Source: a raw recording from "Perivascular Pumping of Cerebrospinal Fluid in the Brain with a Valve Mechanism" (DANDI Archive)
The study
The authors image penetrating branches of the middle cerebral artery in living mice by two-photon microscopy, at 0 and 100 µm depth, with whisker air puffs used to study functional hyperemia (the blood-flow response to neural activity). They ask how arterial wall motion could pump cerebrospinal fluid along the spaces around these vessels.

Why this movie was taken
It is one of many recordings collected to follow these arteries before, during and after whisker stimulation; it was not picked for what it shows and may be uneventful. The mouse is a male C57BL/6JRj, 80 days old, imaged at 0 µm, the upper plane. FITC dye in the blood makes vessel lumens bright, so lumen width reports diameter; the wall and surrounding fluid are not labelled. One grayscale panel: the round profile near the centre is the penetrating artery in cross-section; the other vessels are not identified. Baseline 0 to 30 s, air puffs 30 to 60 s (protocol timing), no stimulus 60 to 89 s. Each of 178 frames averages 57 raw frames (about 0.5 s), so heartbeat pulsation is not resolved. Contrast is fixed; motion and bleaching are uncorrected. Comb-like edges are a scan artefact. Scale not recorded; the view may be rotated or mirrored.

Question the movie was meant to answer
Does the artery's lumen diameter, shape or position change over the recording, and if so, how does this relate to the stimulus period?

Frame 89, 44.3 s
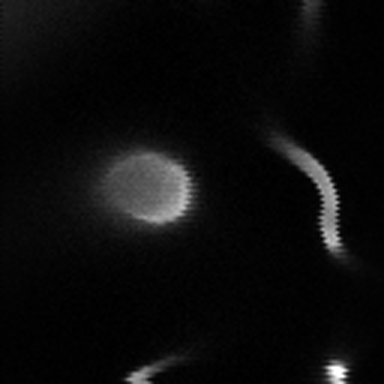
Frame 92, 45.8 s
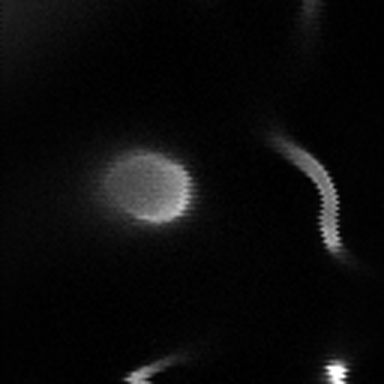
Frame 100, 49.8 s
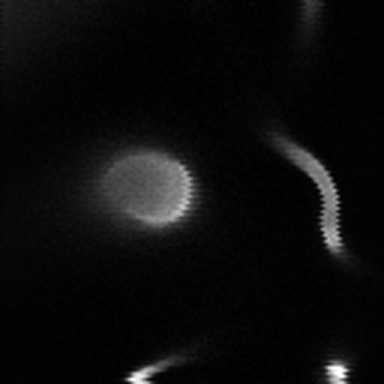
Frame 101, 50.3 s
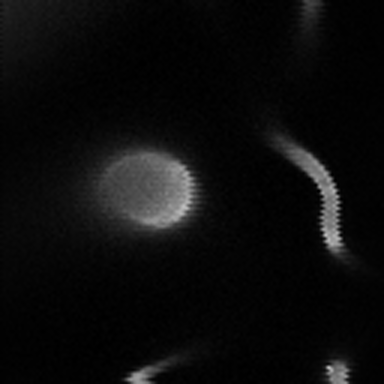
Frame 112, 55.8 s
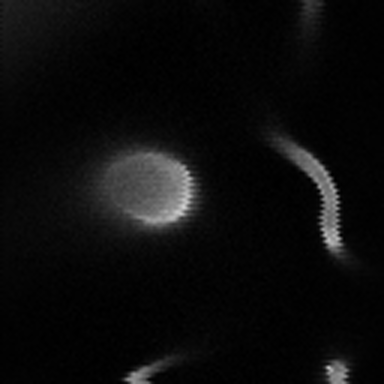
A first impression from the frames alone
A second, abrupt and larger dilation begins about 18 s into a nominally constant stimulus. Seen: after sagging to about 7% above baseline near 48 s, the lumen widens within about two seconds to about 20% at 50.8 s. This is as fast as the first dilation and higher than its 16% peak, with no stimulus change in the protocol. Known: sustained whisker stimulation elsewhere gives an early and a late phase, but the late one is more gradual. Inference: a discrete new vasodilator event (arousal, movement or a whisking bout, a burst of neural activity, or a conducted dilation from another branch) seems more likely than a fixed late phase. The higher second peak shows that the vessel was not at its dilation limit and that relaxation was not exhausted. The first sag therefore reflects tone actively regained or drive withdrawn.

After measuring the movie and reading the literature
Artery widens again midway through whisker puffs
In one recording, about 19 seconds into a nominally steady 30-second train of whisker air puffs, a mouse brain artery widened again within about two seconds, slightly beyond its first widening; smaller repeat widenings occur in 3 of 5 other recordings at varying times, and neither a link to the puffs nor any trigger could be shown.

What caused this event is untested: no puff log, behaviour or neural signal accompanies the movie. What is seen is one event in one artery.

A penetrating artery in mouse 311 widened soon after whisker puffs began, partly relaxed while puffing nominally continued, then widened again. The lumen was 11.1% above baseline at 39.2 s, 3.9% at 48.3 s and 14.1% at 50.8 s, against a baseline scatter of 0.95%. A tighter reference gives 16.2%, about 7% and 18.7%, close to the reader's numbers. The second rise was as steep as the first (6.6 against 6.9% per second) and peaked 2.2-2.7 points higher in seven threshold variants, though one fixed grey level reverses the order.

Half-second averaging could hide a brief jerk but could not create this. The edge moved out at all eight angles, and a neighbouring vessel kept its shape while shifting up to about 1 pixel with each dilation; its width did not change, so blur is not the cause. Some brightness changes elsewhere leave room for a slight focus change alongside. Tissue pushed by a dilating arteriole is known (PMC7441569).

As a kind of event it is ordinary. Later rises of at least 2% per second within the puff period occur in 3 of 5 other movies, none at the main movie's latency, none as steep. That argues against a fixed late phase. They are not clearly tied to the puffs: 5 in 144 s late in puffs, 1 in 180 s before, 4 in 182 s after (p = 0.13). Only the strictest of four cuts favours puffs, from two movies. The synchrony of one deep recording with mouse 313 was picked from 15 pairs; it leaves uneven puff delivery open.

The reader's discrete new vasodilator event is favoured over a fixed late phase, but its nature is inference. In awake mice brief movements dilate arteries within seconds and locomotion adds to whisker responses, so a behavioural burst is the simplest reading, at about 50%. That the first peak was not the dilation limit follows if the second is truly higher. Whether tone was regained or drive withdrawn during the sag was not tested.

The nearest paper opened, PMC9780254, reports a larger late dilation during 30 s of puffs, but progressive and averaged. What remains new is a single abrupt rebound. The source paper could not be opened, so whether it plots this trace is unknown.

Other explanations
- Uneven or interrupted puff delivery (about 20%). For: timing is known only from protocol; recording 6 of mouse 311 and mouse 313 have onsets within 0.5 s of each other (42.8/43.3, 51.8/52.3, 60.4/60.9 s), velocity correlation 0.74. Against: 1 of 15 pairs, chosen afterwards, shift-test p about 0.04; the main movie and recording 8 do not share these times. Not excluded.
- Spontaneous vasomotion or unrelated fluctuation (about 20%). For: rises of at least 2 %/s also occur outside the puffs (5 of 10); intervals near 9 s in two other recordings. Against: the main movie has two unequal episodes 17 s apart and no rhythm, and no rise of 4 %/s or more occurs outside puffs in any movie.
- Fixed astrocyte-dependent late phase (about 5%). The known late phase builds gradually (PMC9780254); this one is abrupt, declines during puffs, and recurs at its latency in 0 of 5 movies. One jittered trial cannot exclude it.
- Conducted dilation from another branch (about 3%). Only one artery is in view.
- Focus, drift, blur, brightness or splice artefact (below 2%). A minor focus change may coexist, but unchanged neighbour width and eight-angle edges argue against it as the cause.

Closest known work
- PMC9780254 (passages read): the nearest. Same: penetrating arterioles, 30 s whisker air puff, two-photon, early and late dilation, late one larger; smooth-muscle calcium drops twice (about 2.5 s and 20-30 s). Differs: averaged, progressive late phase. Left as new: only one single-trial abrupt rebound.
- PMC8802326 (passages read). Same: fast arterial dilations from fidgets and brief motion. Differs: general guide, not this stimulus.
- PMC9010417 (passages read). Same: locomotion changes whisker-evoked haemodynamics. Differs: 2 s stimulus, blood-volume imaging.
- PMC7441569 (passages read). Same: tissue is displaced as an arteriole dilates; dilations of 20% or more are normal. Differs: locomotion-evoked.
- PMC11023696 (passages read). Same: vasomotion near 0.1 Hz and entrainment. Differs: visual stimulus, wide-field.
- PMC12567072 (passages read) and PMC10336390 (references only). Valve theory; no comparable event.
- PMC10509587 and PMC10500159. Tried, not available.

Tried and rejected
- Repeat dilations concentrated in the puff period: an earlier draft said so; the count does not support it at three of four cuts. Withdrawn.
- "Only one equally fast baseline rise": withdrawn. The one baseline rise of at least 2 %/s (mouse 313, 29.0 s) is slower than the main event, and the 1.5 %/s cut gives 3 baseline rises.
- Common latency: the main movie's velocity trace in 38-66 s does not align with the same mouse's other recordings (r = -0.07, -0.17) or mouse 313 (-0.30); mouse 310 gives 0.33.
- Synchrony of recording 6 and mouse 313: r = 0.74, best of 15 pairs, not claimed.
- Motion blur: tested by edge and neighbour widths, not found.
- Lower-edge vessel dimming as a flow surge: not claimed; absent at the first dilation, flickers later, at the frame edge.
- Constant core brightness: an earlier draft called changes small; they reach about 10%.
- One script failed partway (variable name clash); plots redone in a check, its event table stands.

